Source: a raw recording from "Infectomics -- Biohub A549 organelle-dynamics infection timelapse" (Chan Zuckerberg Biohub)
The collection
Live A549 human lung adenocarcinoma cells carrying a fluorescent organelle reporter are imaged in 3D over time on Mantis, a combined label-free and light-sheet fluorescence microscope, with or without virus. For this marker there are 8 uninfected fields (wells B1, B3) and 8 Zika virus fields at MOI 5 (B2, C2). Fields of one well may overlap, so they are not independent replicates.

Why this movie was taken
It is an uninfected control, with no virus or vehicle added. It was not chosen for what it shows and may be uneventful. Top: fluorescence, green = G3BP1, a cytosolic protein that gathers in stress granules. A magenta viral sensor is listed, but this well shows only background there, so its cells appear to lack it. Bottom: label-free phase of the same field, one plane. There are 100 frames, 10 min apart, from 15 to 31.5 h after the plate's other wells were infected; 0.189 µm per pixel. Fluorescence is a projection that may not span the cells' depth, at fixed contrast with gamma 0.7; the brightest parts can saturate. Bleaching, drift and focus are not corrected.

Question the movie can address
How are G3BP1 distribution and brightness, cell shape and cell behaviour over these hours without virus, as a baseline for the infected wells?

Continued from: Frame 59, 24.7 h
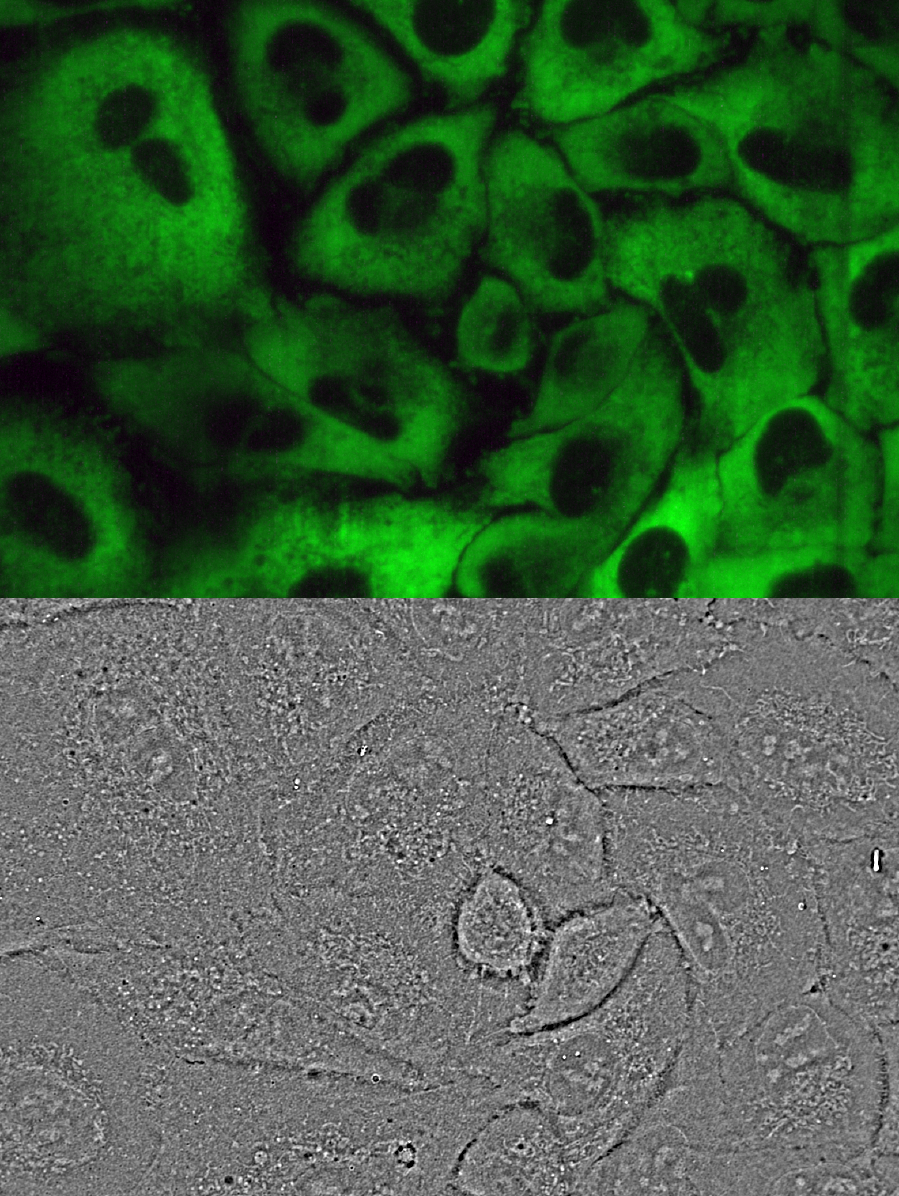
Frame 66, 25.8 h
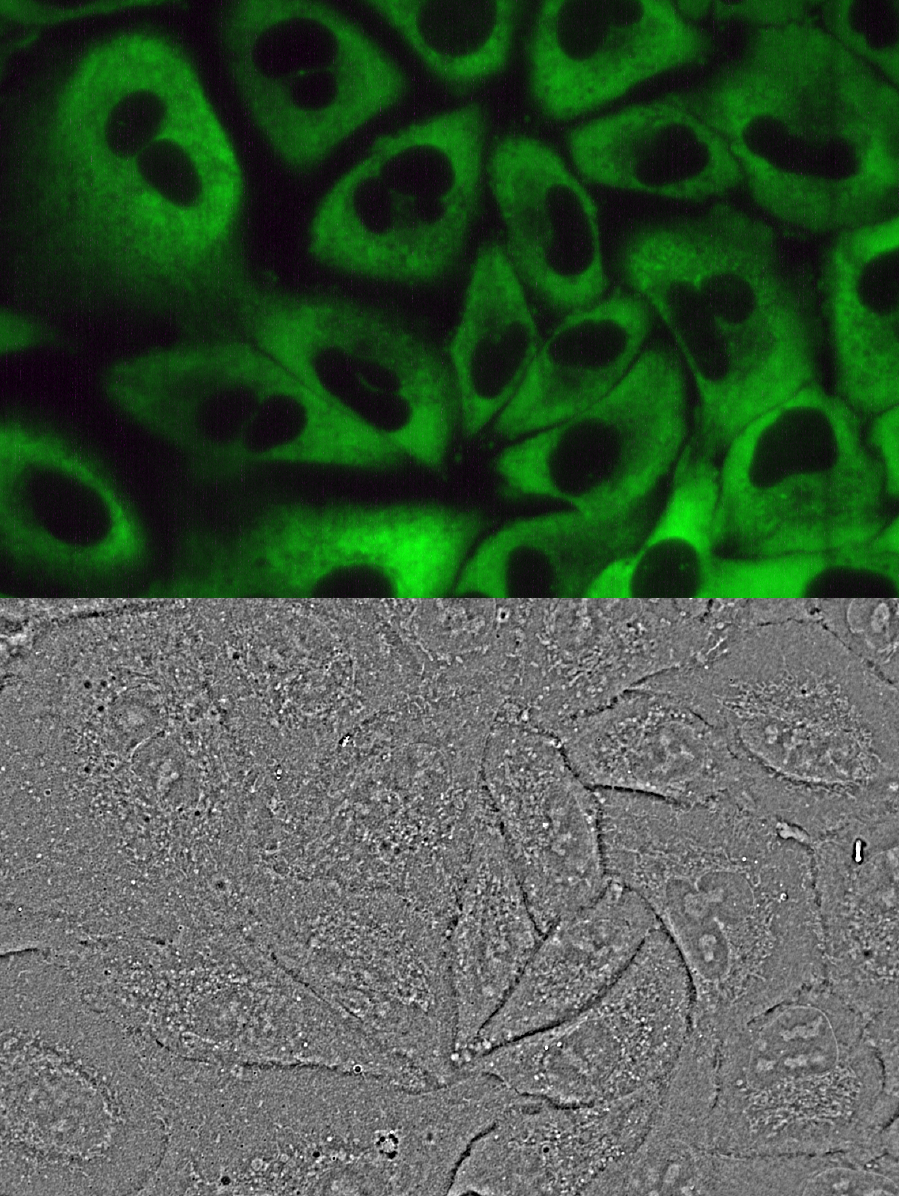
The central daughters complete mitotic exit, respreading before their nuclei fully clear. The left one, still compact at 24.7 h, catches up quickly: by 25.0 h it is a flat diamond, and it then lengthens into a spindle beside its sister. Their tips converge on neighbouring cells, partly filling the space the mother vacated. Nuclear recovery is slower, with G3BP1-poor areas becoming dark and sharp-edged by about 25.5 h, roughly an hour after division, as expected if sealed nuclei expand while excluding this cytosolic protein. Both emerge as fairly smooth ovals, so the lobing seen in earlier daughters is not an inevitable result of division here. G3BP1 stays smooth throughout.

A cell at the lower right margin is round by 24.8–25.0 h, has a blebbed-looking edge at 25.2 h and flattens again by 25.5 h. That sequence matches the other divisions, so it is probably another mitosis mostly out of view. The cell below the central daughters draws in its lower edge to a point. The cleft speck fades after 25.3 h, but its nucleus also blurs, so a focal change could hide it.

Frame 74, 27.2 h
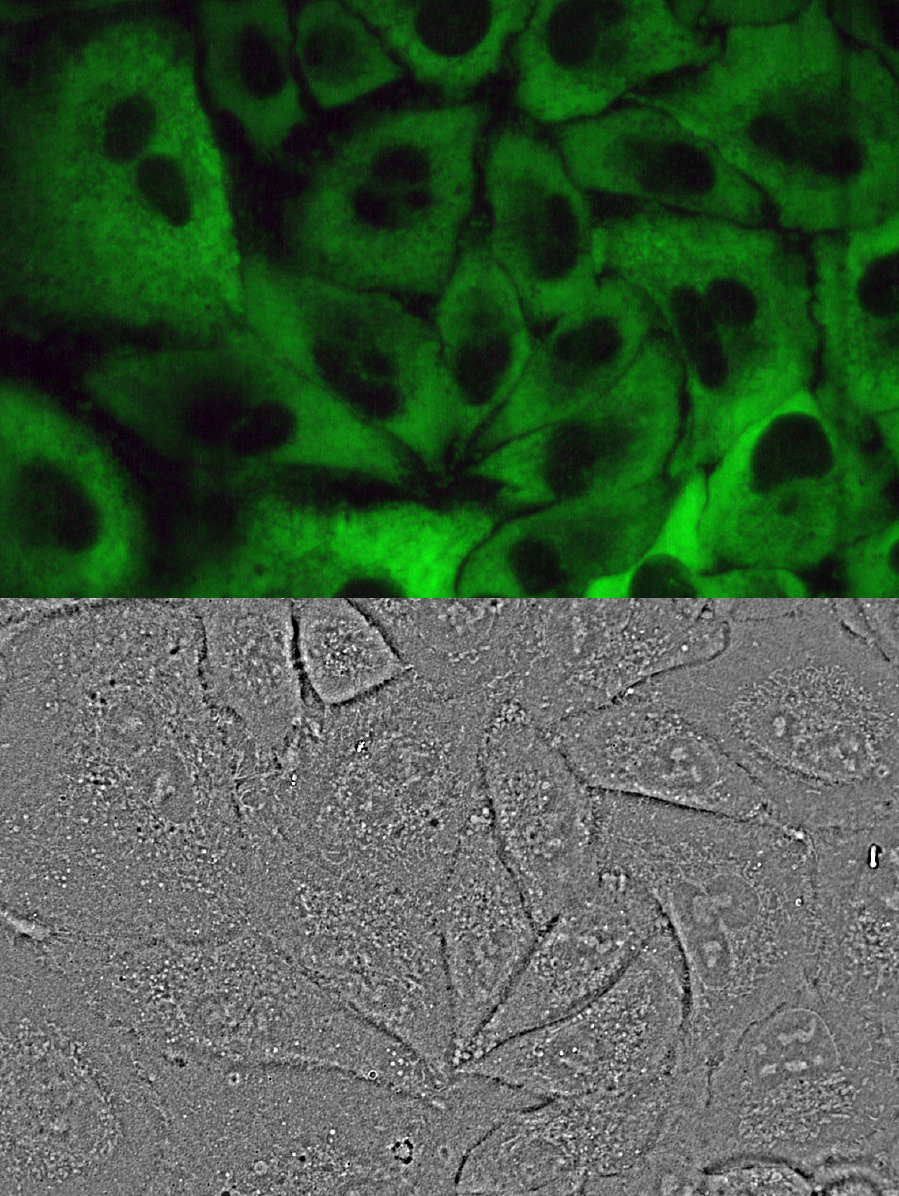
The two-lobed cell beside the large upper-left cell passes through mitosis. It still excludes G3BP1 from its nuclear area at 26.2 h. By 26.3 h G3BP1 fills that area and the margins are retracting, as expected after envelope breakdown. The cell is round with radiating retraction fibres at 26.5 h, and at 26.7 h it elongates with a G3BP1-poor band toward one side, probably in anaphase. Two heavily blebbing daughters are present by 26.8 h, so breakdown to division took about 30 min. The left daughter flattens quickly into the vacated space behind an irregular leading margin, while the right stays compact. Each has one visible G3BP1-poor nucleus, clearer in the left, so the mother's lobing has not obviously been inherited.

A cell at the lower right margin rounds and divides at nearly the same time, again mostly out of view. G3BP1 shows no granules through either mitosis.

Elsewhere, gaps narrow and nuclei soften across the sheet from 26.0 h, more likely a lower focal height than coordinated spreading. The cleft speck is at most faint. The upper lower-right sister's nuclear indentation has smoothed, so its shape still fluctuates.

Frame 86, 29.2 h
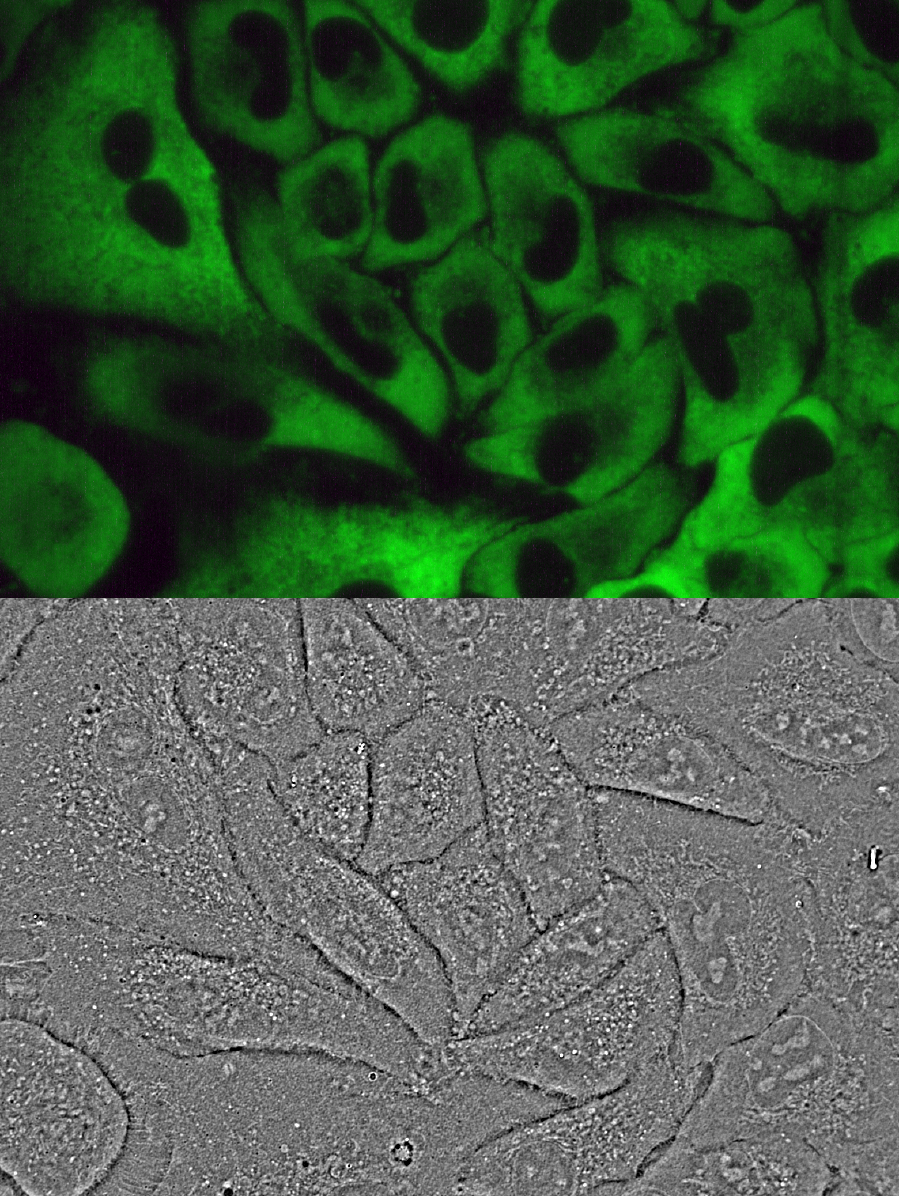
The broad cell with the three-lobed nuclear area, just below the recent upper-left daughters, divides. It is still spread and excludes G3BP1 from its nucleus at 27.8 h. By 28.0 h exclusion is largely lost and its margins are retracting on fibres, and by 28.2 h it is a sphere with a faint dark central patch, probably condensed chromosomes. At 28.5 h two G3BP1-poor bands about 11 µm apart mark anaphase, and by 28.7 h there are two blebbing daughters, the left smaller. So this lobed or multinucleate cell gathered its chromosomes into two sets, not several, suggesting a bipolar spindle. The right daughter has a dark, sharp-edged nucleus by 28.8 h, and by 29.2 h the daughters abut and both exclude G3BP1.

The lower-left cell rounds between 29.0 and 29.2 h, G3BP1 entering its nuclear space and retraction fibres fringing it: probably another mitotic entry.

Both earlier upper-left daughters now have indented nuclei, the left C-shaped, so my note that lobing was not obviously inherited was premature. The diagonal gap at centre widens alongside stronger phase borders, probably cell narrowing, though focus may contribute. G3BP1 forms no granules.

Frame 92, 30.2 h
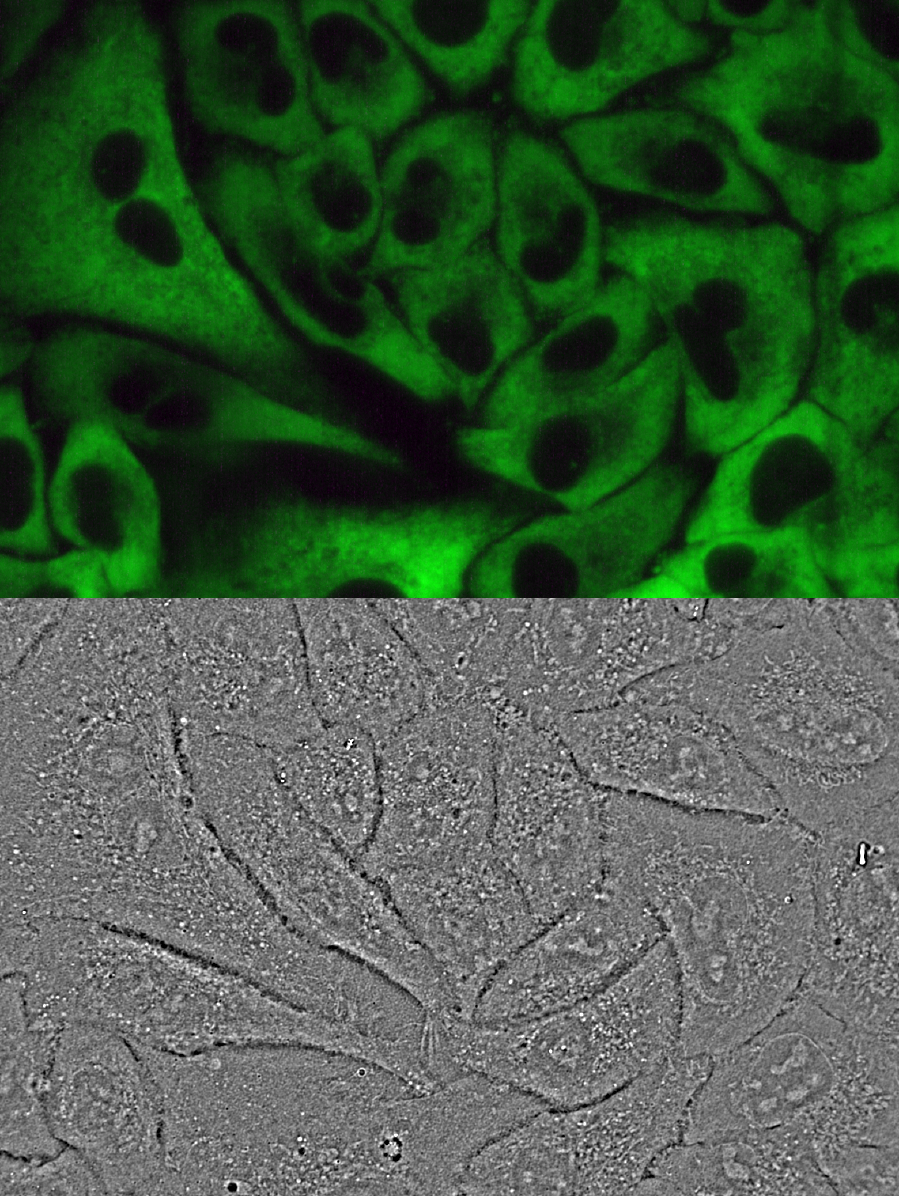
The lower-left cell completes mitosis, confirming that its rounding was mitotic entry. By 29.3 h it is a compact sphere with a narrow G3BP1-poor streak, probably the metaphase plate seen edge-on. At 29.5 h it is displaced toward the field edge with an irregular margin, probably anaphase or cytokinesis partly out of view. Two daughters are evident by 29.7 h, the right one blebbing around a curved G3BP1-poor band, probably compact chromatin. That daughter spreads by 30.0 h, and its nucleus becomes a broad, well-defined G3BP1-poor oval by 30.2 h, roughly half an hour after division and sooner than in the central daughters.

In the pair from the three-lobed cell, the left nucleus clears to an oval, while G3BP1-containing cytoplasm now partly divides the right one, probably at an envelope fold. The diagonal gap stays open, and fine strands at the elongated cell's tip suggest retraction fibres. G3BP1 remains granule-free through this division.

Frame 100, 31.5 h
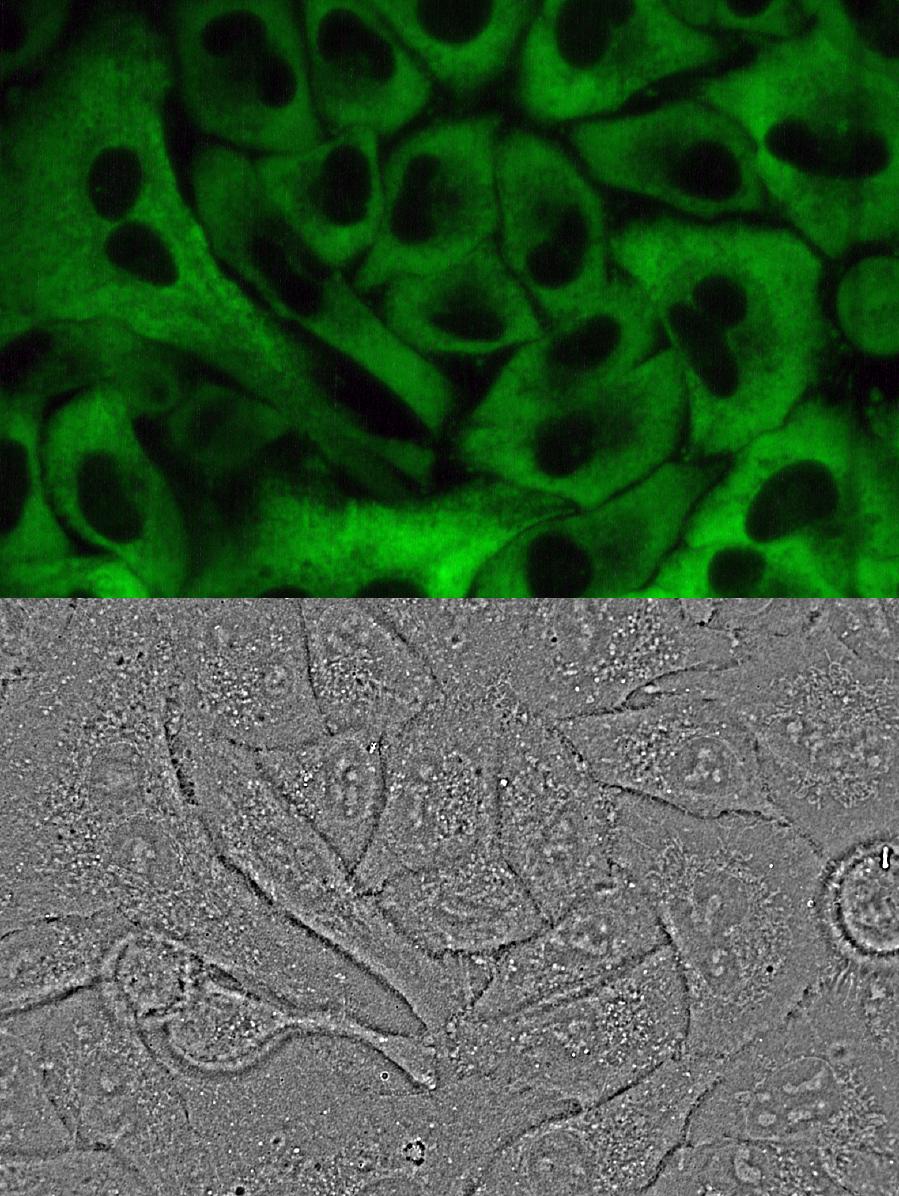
The elongated cell at left divides while still tethered by its long tail. It is spread with a G3BP1-poor nucleus until 30.5 h, but by 30.7 h exclusion is lost and its body has retracted into a teardrop. It is a sphere at 30.8–31.0 h, blebs and cleaves at 31.2 h, and is two distinct daughters by 31.3 h, about 40 min after breakdown. The right daughter keeps the tail, so adhesions at the tip noted earlier probably survived mitosis and may guide its respreading. The cell's dim G3BP1 again fits rounding out of the imaged depth. The large upper-left cell extends or thickens a tapered margin alongside.

A cell at the right margin loses sharp nuclear exclusion within the same 10 min, by 30.7 h, and rounds up, leaving retraction fibres. Its visible part is still undivided at 31.5 h, about 50 min later, so mitotic timing varies or this cell is delayed.

A small central cell pulls in its lower tip by 31.3 h as its nucleus broadens. G3BP1 stays granule-free, ending this baseline with continued division and no visible stress response.

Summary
These uninfected A549 cells behave as a growing, mobile epithelial sheet in which G3BP1 stays dispersed in the cytoplasm and out of interphase nuclei. In other work, G3BP1 condenses with untranslated mRNA when translation initiation stalls, and Zika virus disrupts granules induced by arsenite [PMC6613768]; no cell-wide condensation appears here. The main changes come from division. Cells pull in their margins, leave retraction fibres and round up as G3BP1 floods the former nuclear space, consistent with envelope breakdown, and most divide about 20–40 min later. Daughters respread and exclude G3BP1 again, some within 10–20 min and others only after an hour, probably as sealed nuclei expand without importing it. Divisions cluster at 16.7–17.5 h, pause, then recur at 24.3–24.5 h (two cells, one at the upper right corner), probably 25.2 h at the margin, 26.8 h (two cells), 28.7 h, 29.7 h and 31.2–31.3 h. Cells also migrate, open and close gaps, and reshape their nuclei. The large upper-left cell moves into the bare space and covers most of it by about 19.8 h. A cell at the right margin is still rounded at 31.5 h.

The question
The movie answers this partly. It clearly shows G3BP1 distribution: diffuse, nucleus-excluded and without a stress-granule pattern in interphase (21.8, 31.5 h), and mixed smoothly through mitotic cells (17.3 h). Compact bright spots do not become more numerous with time, though small or dim granules could be missed, especially in the soft 15.0 h frame. Cell behaviour is also clear: repeated division, migration and contact remodelling, with no death recognised in view. Rounding, brief blebbing at division and local dimming must therefore not be scored as infection effects on their own. Nor should a G3BP1-free gap be read as bare substrate, because phase shows thin cell margins where fluorescence is dark. Field-average G3BP1 signal falls by about a quarter from 15.2 to 31.5 h, and by a similar fraction in two other uninfected fields, one in the same well. Some dimming is thus part of the baseline, but bleaching, focus, cell thickness and real protein loss cannot be separated.

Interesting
1. Nuclear shape is unusually labile. Daughters emerge lobed (17.8–18.7 h) or oval (25.5 h), and the upper lower-right sister smooths, relobes and smooths again. A three-lobed cell nevertheless separates two chromosome sets at 28.5 h. Uneven envelope assembly and cytoskeletal forces could contribute. The shape changes are well supported, the causes are not. Chromatin, lamin and tubulin imaging in 3D, with actin or microtubule perturbation, would test this.

2. A few G3BP1 dots last for hours without stress. One cell keeps a speck at its nuclear cleft from 15.2 h to about 25 h, with none evident at 31.5 h, and the lower of the lower-right sisters carries a dot over its nucleus from 19.0 to at least 24 h. They could be small condensates, a centrosome-associated structure or trapped cytoplasm. I am sure they persist, but not of their identity. Photobleaching recovery, plus PABP, lamin and pericentrin labelling, would discriminate.

3. The elongated left cell divides while tethered, and one daughter keeps the tail (31.3–31.5 h). Residual adhesion may guide respreading. The tether is clear, guidance is a guess. Paxillin imaging and laser cutting of the tail would test it.

